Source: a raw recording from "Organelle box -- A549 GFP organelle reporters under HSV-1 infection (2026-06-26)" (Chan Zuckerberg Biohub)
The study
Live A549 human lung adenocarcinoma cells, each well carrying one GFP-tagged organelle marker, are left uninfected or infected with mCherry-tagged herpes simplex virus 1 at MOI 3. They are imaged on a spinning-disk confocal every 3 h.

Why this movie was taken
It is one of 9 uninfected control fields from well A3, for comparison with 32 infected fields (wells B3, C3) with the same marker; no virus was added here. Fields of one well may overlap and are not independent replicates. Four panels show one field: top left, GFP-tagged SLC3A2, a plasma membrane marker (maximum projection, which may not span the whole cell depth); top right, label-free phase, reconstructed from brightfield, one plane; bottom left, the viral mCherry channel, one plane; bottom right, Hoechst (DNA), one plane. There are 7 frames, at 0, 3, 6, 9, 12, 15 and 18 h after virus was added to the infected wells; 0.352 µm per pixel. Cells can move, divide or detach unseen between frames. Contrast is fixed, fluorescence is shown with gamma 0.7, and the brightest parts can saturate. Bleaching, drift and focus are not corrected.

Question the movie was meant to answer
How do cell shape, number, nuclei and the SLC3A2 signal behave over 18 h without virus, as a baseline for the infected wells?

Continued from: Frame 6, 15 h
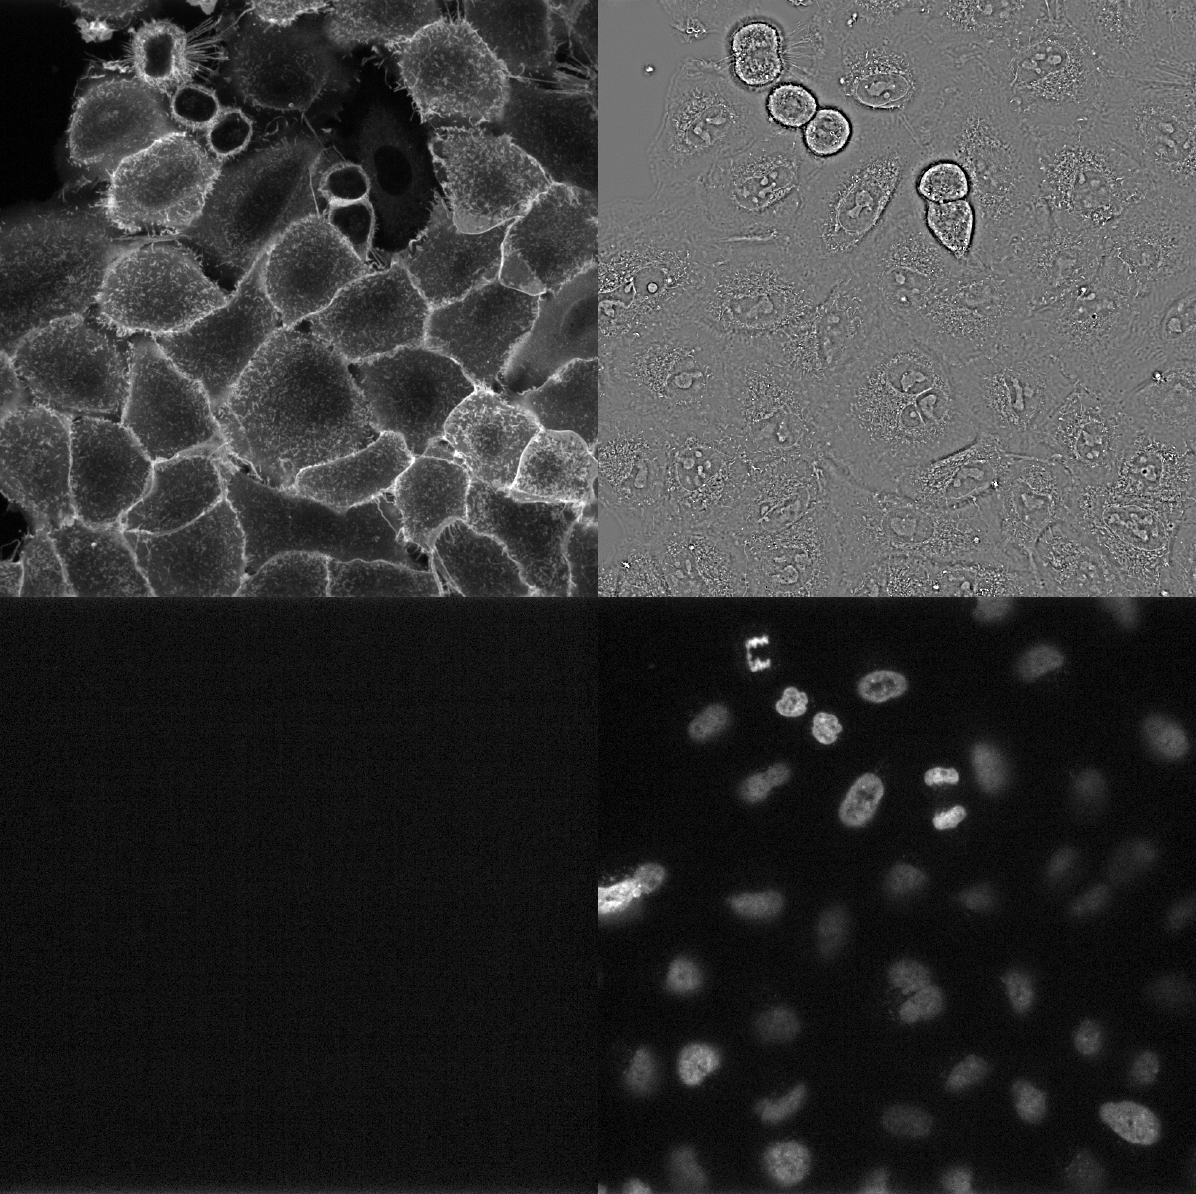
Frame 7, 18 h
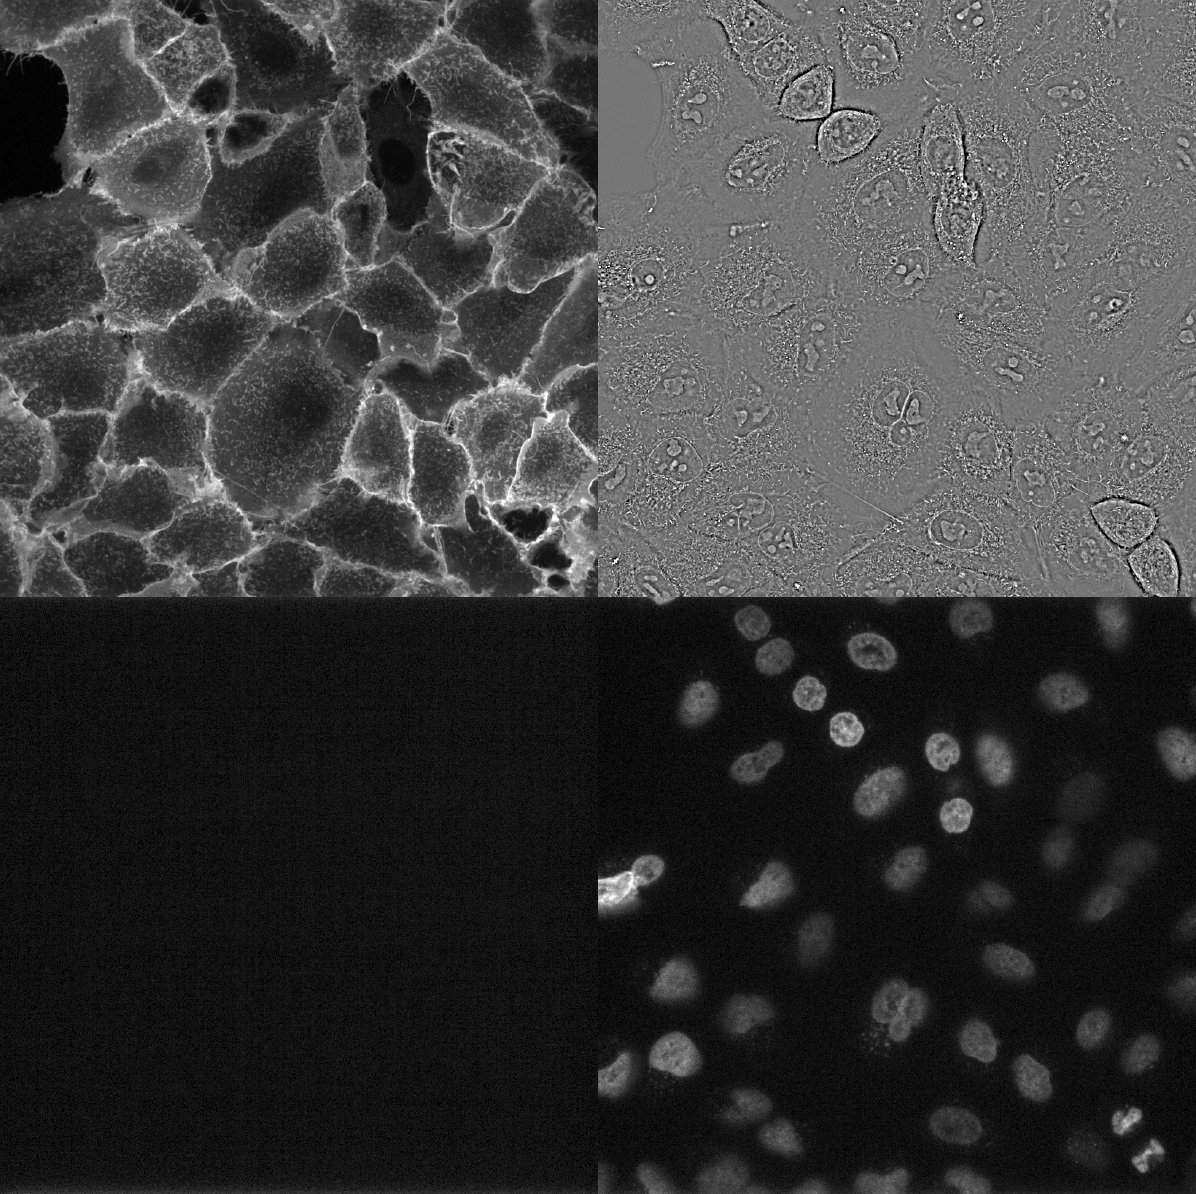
The daughters seen at 15 h have left mitosis, but they respread at different rates. The anaphase cell has produced two flattened cells with similar intact nuclei about 13 µm apart and no visible chromatin link, so the possible bridge I raised probably resolved. The four daughters of the spindle-shaped pair have round, decondensed nuclei yet remain compact and phase-bright. One pair is elongating into its parent's narrow shape, its nuclei now about 23 µm apart, so that form may be heritable in this lineage, or these daughters are simply slow to spread.

At lower right, a cell with one large nucleus at 15 h has been replaced by two daughters with dense, irregular chromatin about 14 µm apart, probably in late telophase. The dark pockets in SLC3A2 there probably mean the tall cells rise above the projected planes, not that they lost membrane.

Smooth lamellae fill many corners, leaving the sheet nearly confluent. Neither the trinucleate cell nor the Hoechst-saturated cell at the margin ever visibly divided. Without virus, the baseline is proliferation and spreading, with retained SLC3A2, dark mCherry and no clear death.

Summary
These A549 cells crawl, divide and respread until subconfluent islands become a nearly continuous sheet. At 0 h, SLC3A2 marks flat cells with apical projections, fine edge fibres and bright shared borders, beside bare substrate. At 3–6 h, one rounded cell is replaced by two small cells, and another condenses its chromatin. At 9 h, one cell shows a metaphase plate and another is in anaphase; each is rounded on retraction fibres that keep it tethered to its former footprint. By 12 h, probable daughters have flattened at both sites, two large flat cells have probably divided unseen, and another cell has entered mitosis. At 15 h, two compact cells have each probably given two daughters, while an upper cell is in probable anaphase. By 18 h, most daughters have intact nuclei and are spreading, another late division appears at lower right, and little substrate remains bare. SLC3A2 follows each shape change, lining rounded surfaces and new borders. mCherry stays dark.

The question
Partly answered. Without virus, cells stay attached, round only transiently, divide and respread; 9, 15 and 18 h show this best. Visible nuclei rise from about two dozen to more than 40, by division and perhaps also entry across the field edge; single-plane Hoechst makes counts approximate. The area with clear SLC3A2 signal grows from roughly 64% to 92% of the field, apart from a sampling-related dip at 3 h. Three other fields of this well show the same rise in nuclei and cover. Interphase nuclei mostly remain oval or lobed, with chromatin condensing only in apparent mitosis. Hoechst per nucleus falls by about half here, but not in every control field, so focus, bleaching and dye dilution cannot be separated. I saw no clear death, though 3 h sampling could miss it. SLC3A2 stays at surfaces and borders without sustained loss or redistribution, and its brightness where present ends close to its start, but changing projection depth and uncorrected bleaching prevent a firm intensity baseline. Four fields of one well, possibly overlapping, do not measure variation between wells.

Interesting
1. Two compact, Hoechst-bright cells appear to divide within the same interval, and their daughters remain compact at 18 h. They may be sisters sharing a heritable low-spreading state. They are also very motile: nuclear size and nucleoli suggest that they changed places, one covering about 65 µm between 6 and 9 h. Confidence is moderate, because 3 h gaps make tracking uncertain. Tracking every 10 min, then isolating clones and measuring spread area, would test this.

2. The trinucleate cell stays attached and undivided for 18 h, its three bodies probable at 0 h and clear by 6 h, and occupies a broad area at the end. A flat cell at the margin with saturated Hoechst signal also never visibly divides, and another uninfected field holds a large, Hoechst-bright binucleate cell. Failed cytokinesis followed by cell-cycle arrest could explain them; in other work, drug-induced polyploid A549 giants flatten and rest for weeks (PMC6199859). Persistence is fairly certain, the cause speculative. Z-stacks, FUCCI reporters and p21 staining would help.

3. One spread cell remains low in SLC3A2 throughout while its neighbours stay bright. Stable differences in tag expression are likely, though a lower cell height could contribute. Persistence is likely; whether total SLC3A2 is low is unknown. Surface CD98 antibody staining with full z-stacks would separate these.

